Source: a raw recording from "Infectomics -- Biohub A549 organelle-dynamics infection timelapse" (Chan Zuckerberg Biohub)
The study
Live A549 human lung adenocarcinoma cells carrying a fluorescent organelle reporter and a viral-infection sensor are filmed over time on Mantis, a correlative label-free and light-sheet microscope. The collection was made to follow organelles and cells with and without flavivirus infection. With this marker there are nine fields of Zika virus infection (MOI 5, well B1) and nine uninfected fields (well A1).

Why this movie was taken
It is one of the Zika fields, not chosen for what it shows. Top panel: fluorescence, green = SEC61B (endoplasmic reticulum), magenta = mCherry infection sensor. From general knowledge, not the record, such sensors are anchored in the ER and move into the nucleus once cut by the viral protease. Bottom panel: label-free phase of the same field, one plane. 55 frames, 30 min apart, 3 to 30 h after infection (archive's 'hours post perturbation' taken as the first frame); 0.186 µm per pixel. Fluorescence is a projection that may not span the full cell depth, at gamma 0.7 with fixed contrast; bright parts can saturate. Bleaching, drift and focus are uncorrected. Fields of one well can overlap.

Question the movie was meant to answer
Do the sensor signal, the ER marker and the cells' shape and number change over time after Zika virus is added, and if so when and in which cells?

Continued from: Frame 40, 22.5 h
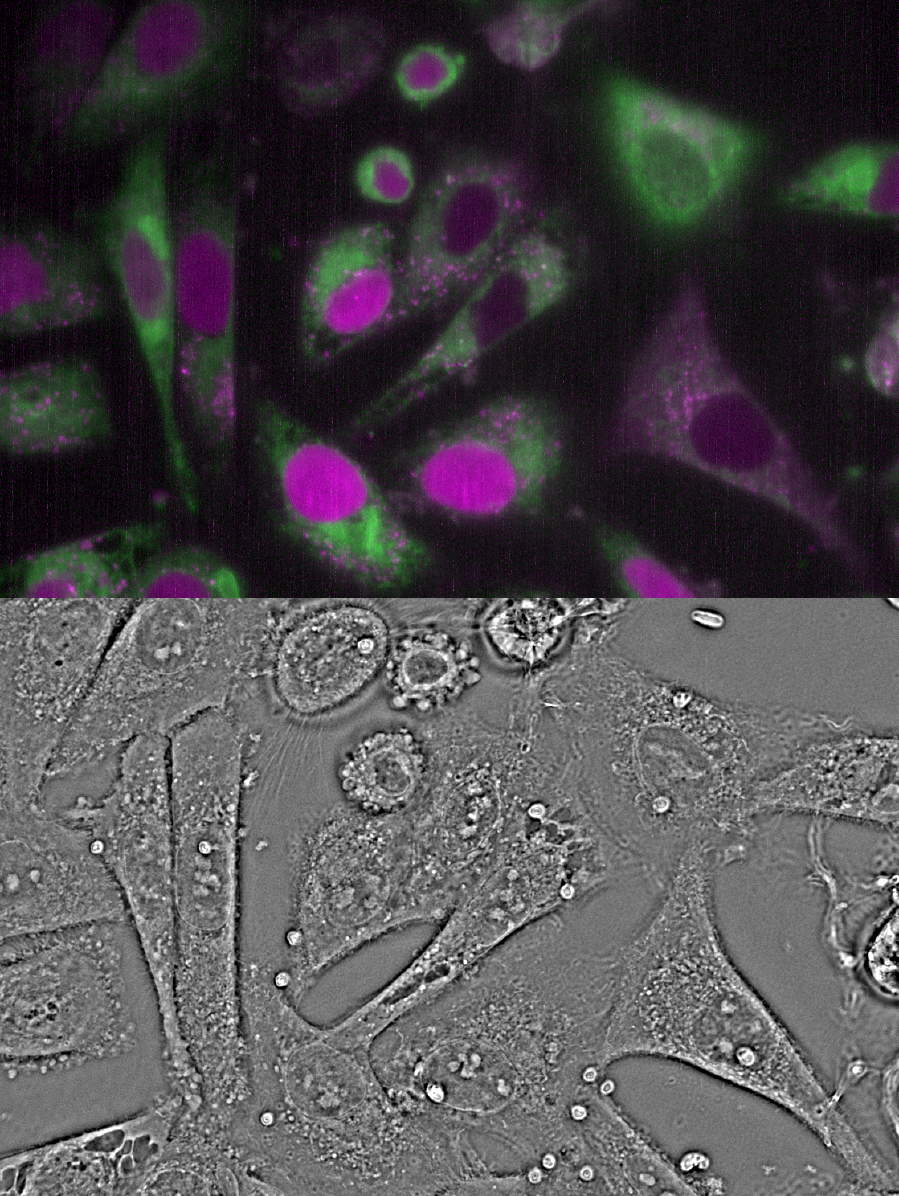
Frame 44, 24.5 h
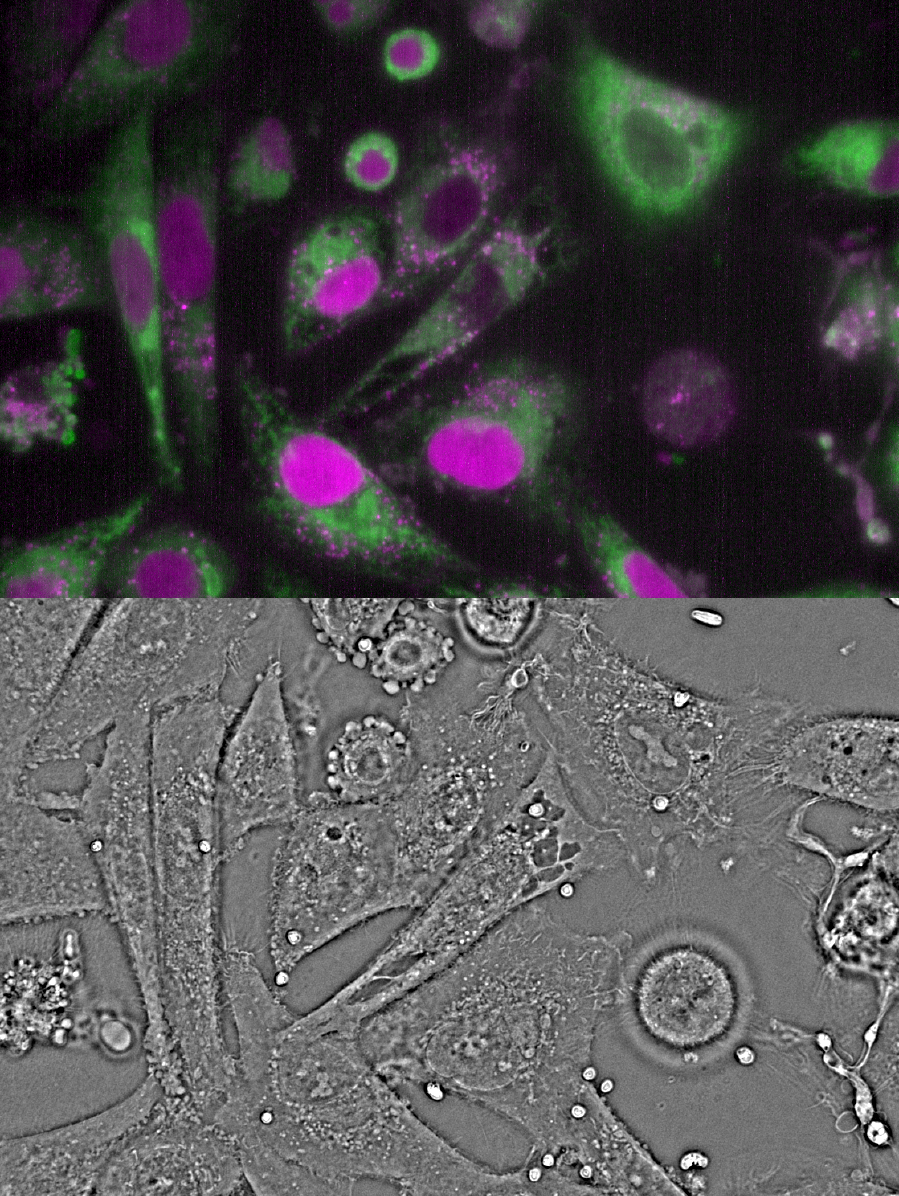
The long cell near the top has divided, confirming that its loss of nuclear sensor was mitotic envelope opening: the 22.5 h oval is replaced by two smaller cells by 23.0 h, and the lower daughter refills its nucleus with mCherry by 23.5 h, then spreads into a spindle, reflecting resumed import.

The large triangular cell at right follows the same path more slowly. It contracts by 23.0 h and becomes a smooth sphere by 23.5 h, with mCherry dispersed. It remains undivided at 24.5 h, whereas the first mitosis here, and rounded cells followed in the uninfected fields, became two within one 30-min interval. Mitotic delay or death is possible.

The SEC61B-positive cell at the left edge collapses into blebs between 23.5 and 24.0 h, apparently dying without prior nuclear sensor filling; such death need not be virus-driven.

Above the slit, the sensor-positive cell develops round gaps in its dense ER by 24.0–24.5 h, suggesting vacuoles. Flavivirus-induced vacuolation fits, as does general stress. In the first division's upper daughter the clearings enlarge at both ends, with thin SEC61B strands between them.

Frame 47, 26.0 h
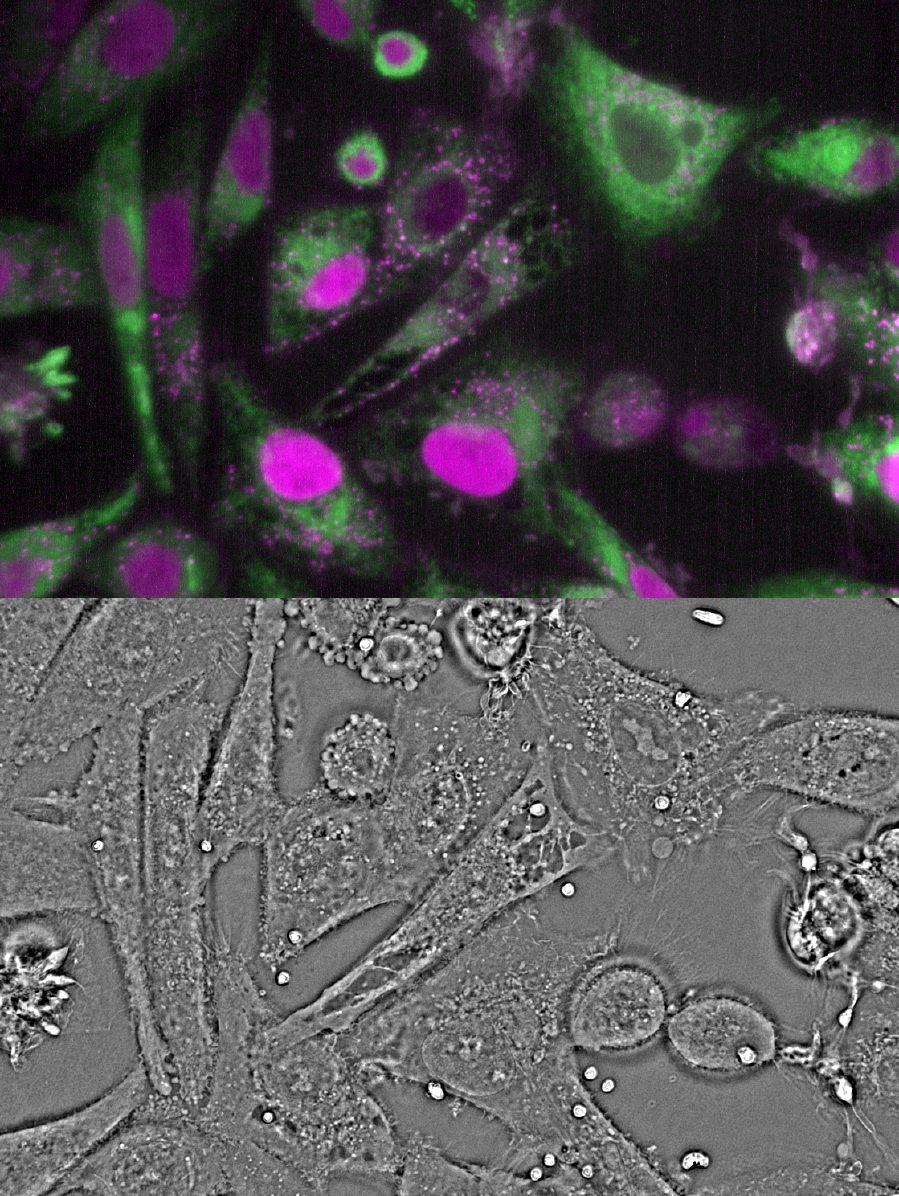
The large cell at right was in mitosis and has now furrowed: its sphere pinches by 25.0 h, two lobes stand apart by 25.5 h, and both remain rounded at 26.0 h. Its strong nuclear sensor before rounding did not block furrowing, and its earlier loss of nuclear mCherry is well explained by mitotic envelope opening. A brighter mCherry patch in the right daughter by 26.0 h may be early nuclear re-import.

In the cell left of the slit, nuclear mCherry keeps rising, but its dense ER mass thins and breaks into strands while SEC61B across the field brightens, so the perinuclear packing is not permanent. The first division's upper daughter keeps its elongated lower clearings and a mesh of SEC61B strands above, still without strong nuclear sensor. These may be vacuoles or openings in thinning cytoplasm.

In the cell above the slit, the ER gaps become less distinct, weakening progressive vacuolation, although a focus change could hide them. The SEC61B-bright triangular cell again shows a round, ER-excluding compartment beside its nucleus, as it did from the start, so this is probably a long-standing vacuole or micronucleus rather than a late effect.

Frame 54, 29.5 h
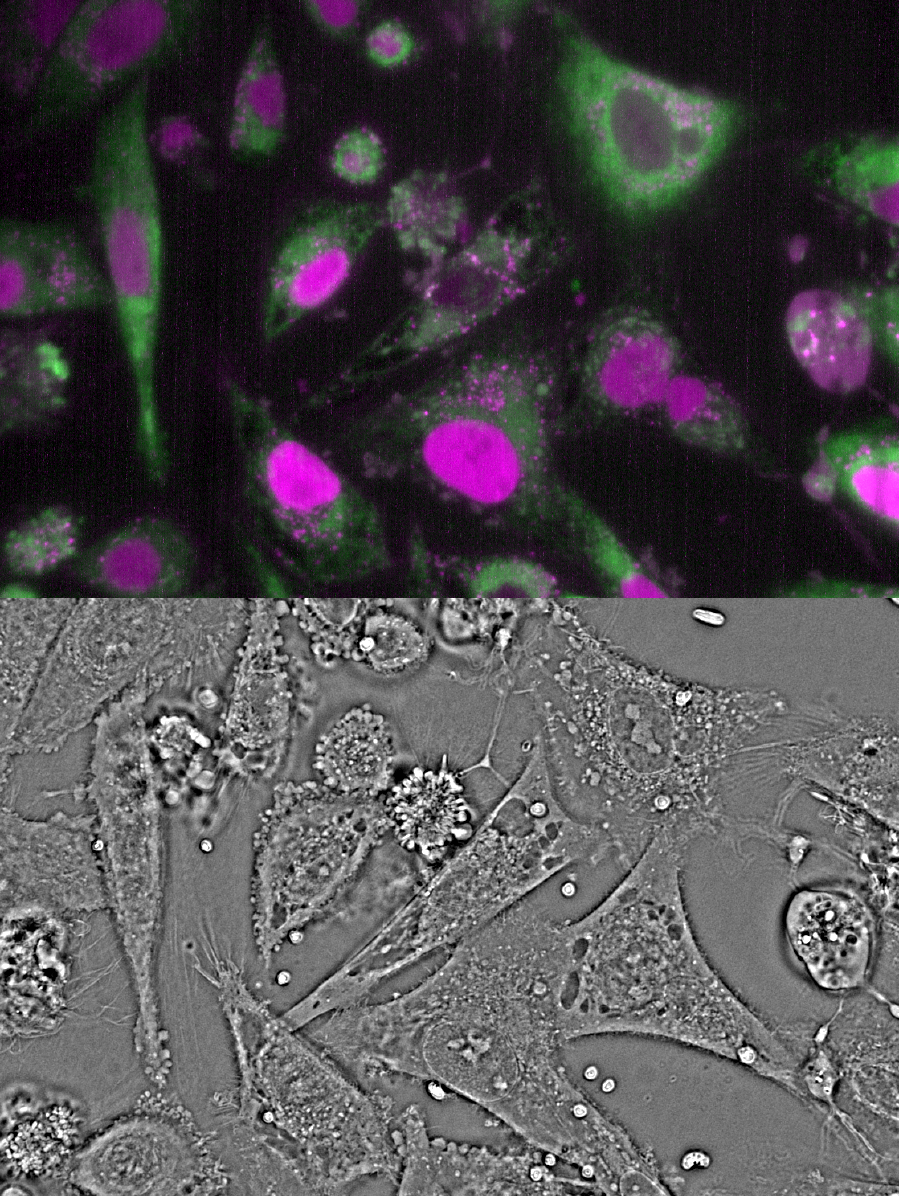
Three attached cells collapse within about an hour, probably dying: the puncta-rich cell beside the first division's upper daughter and a SEC61B-positive cell at the lower-left corner between 28.0 and 28.5 h, then the narrow neighbour of the SEC61B-bright spindle at left by 29.0 h. All become blebbed, phase-bright masses, suggesting apoptosis-like contraction. Nuclear mCherry was low in the first and moderate in the last, while the two brightest nuclei below remain in spread cells, so sensor level does not predict death order. Virus-induced killing is plausible, since lasting collapsed masses are not seen in the sampled uninfected fields. By 29.5 h the long cell's lower daughter also draws in its lower end.

The latest daughters re-import mCherry into their nuclei by 27.0 h and re-spread. The narrow junction between them widens by 28.5 h, and by 29.0 h their nuclei, one clearly smaller, abut within what looks like one triangular cell without a visible border, with vacuole-like clearings at its margin. Cytokinesis probably regressed before abscission, though overlap could look similar.

The collapsed cell at right swells into a smooth, mCherry-filled balloon, probably through membrane failure. The first division's upper daughter loses much of its open meshwork while its nucleus stays dim, weakening progressive vacuolation.

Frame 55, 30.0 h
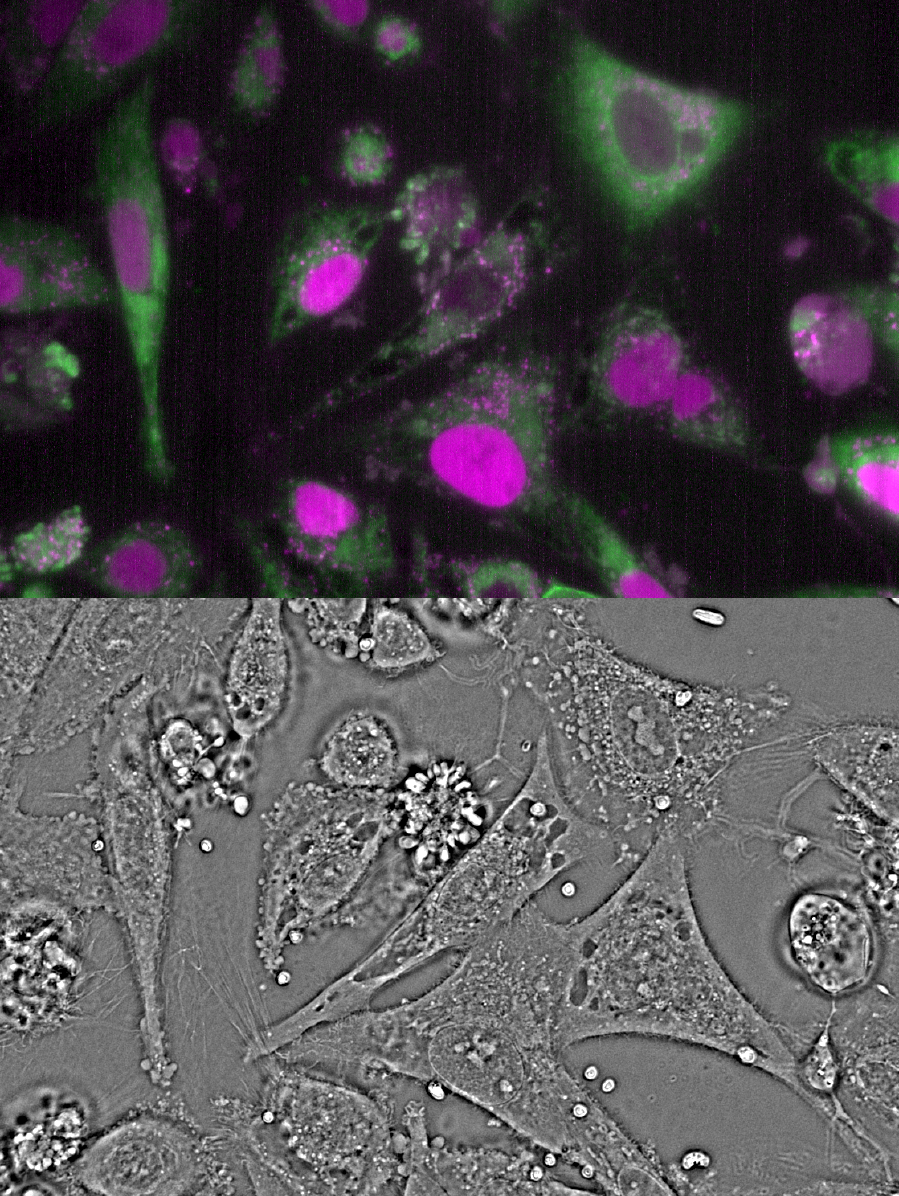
The cell left of the slit, one of the two spread cells with the brightest nuclear mCherry, abruptly withdraws its upper arm and becomes compact. A fan of retraction fibres marks its old reach in phase, so contractility has probably overcome its adhesion there. Its nucleus shifts and looks smaller but still holds the sensor, so this could be ordinary retraction, early mitotic rounding or the start of collapse; earlier cells here rounded and then divided. The long cell's lower daughter contracts further and its nuclear mCherry drops by about a third, a possible early collapse, although a shift out of focus could contribute.

The collapsed cell beside the first division's upper daughter puts out larger blebs, now holding SEC61B around an mCherry-hazy core, which strengthens the case for death. The balloon at right stays swollen as its mCherry evens out and its puncta gather on one side, fitting loss of internal organization.

Round ER gaps reappear in the cell above the slit, keeping vacuolation possible. The abutting nuclei still share one triangular outline, favouring a binucleate cell. The first division's upper daughter ends with a dim nucleus, so strong filling remains cell-specific. In uninfected fields at this hour the sampled nuclei stay dimmer than their cytoplasm, so nuclear filling is tied to the virus-treated well, though its link to death remains unproven.

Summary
In A549 cells, SEC61B-labelled ER runs from the nuclear envelope into the cytoplasm. Flaviviruses are known to translate and replicate on this membrane, and the sensor presumably reports the viral protease there by moving to the nucleus. From 3 to about 8 h the cells spread, retract and rearrange contacts, with mCherry mainly in cytoplasmic puncta and only faint haze in some nuclei. Nuclear mCherry then climbs steadily in several cells: it passes the cytoplasmic level at about 11–12.5 h, reaches about three times that level by 19.5 h, and is intense by 22.5 h and after. In the cell left of the slit, ER packs under the nucleus from about 14 h, is tightest at 16–20 h and thins again after 22.5 h, possibly a replication site; Zika-infected HeLa cells form such compartments from about 16 h [PMC10754076], although cell shortening could crowd it too. Proliferation continues, with divisions at about 8, 13 and 23 h and a furrowing at 25 h that probably regressed. Collapses occur at 14–14.5, 16–16.5 and 23.5–24 h, and three more cluster at 28–29 h. At 30 h bright, dim and dead cells coexist.

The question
Largely yes for the sensor, less so for the rest. Nuclear sensor clearly rises in some cells (compare 3.0, 10.5, 22.5 and 30.0 h), most strongly below centre and in the cells left of and above the slit, where the nucleus ends 4 to 8 times brighter than its cytoplasm. It stays weak in the SEC61B-bright triangular cell and the first division's upper daughter. Sampled nuclei in an uninfected field stay below their cytoplasm to 30 h, no comparable filling is evident in two further uninfected fields, and another Zika field fills its nuclei on a similar schedule, so filling goes with infection. Overall SEC61B roughly halves by 16.5 h, but uninfected fields dim comparably or in part, so the early fall is not evidence of virus-driven ER loss; afterwards SEC61B recovers partly in uninfected fields and little here. Many cells become narrower or blebbed. Lasting collapsed masses increase from none before 14 h to several by 30 h, and none were seen in the sampled frames of three uninfected fields. Bare substrate here stays roughly level after about 10 h, while uninfected cells close most of theirs; another Zika field also closes some. Division, death and migration across the edges all change cell number, so one field gives no reliable net count. All fields of a condition come from one well, and viral staining is still needed to prove which cells are infected.

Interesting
1. Nuclear mCherry disperses before rounding and returns afterward (12–14 h, 21–23.5 h, 22–27 h), so mitosis can mimic sensor loss. Confidence is high. A chromatin marker and a cleavage-resistant sensor would separate mitosis, leakage and cleavage.

2. The large sensor-positive cell at right stays rounded from 23.5 h, furrows by 25.0 h, and ends with two abutting, unequal nuclei in one outline, whereas five rounded cells in uninfected fields each became two within 30 min. Cytokinesis may have failed after a prolonged mitosis; Zika is reported to disturb mitosis in neural progenitors [PMC5180086], but one cell cannot establish the link here. Confidence is moderate; membrane and midbody labels, with failure rates compared between infected and uninfected fields, would test it.

3. Collapse does not follow sensor brightness: the left-edge cell collapses at 23.5–24 h without prior nuclear filling, while very bright cells persist to 30 h. The scarcity of collapse in uninfected fields argues against light stress alone, if illumination was the same. Death may depend on bystander signals or infection stage, and reporter expression may distort brightness. Confidence in the mismatch is moderate and in its cause low. Caspase reporters, viral RNA or NS protein staining, nuclear-to-cytoplasmic sensor ratios and reduced-light controls would help.

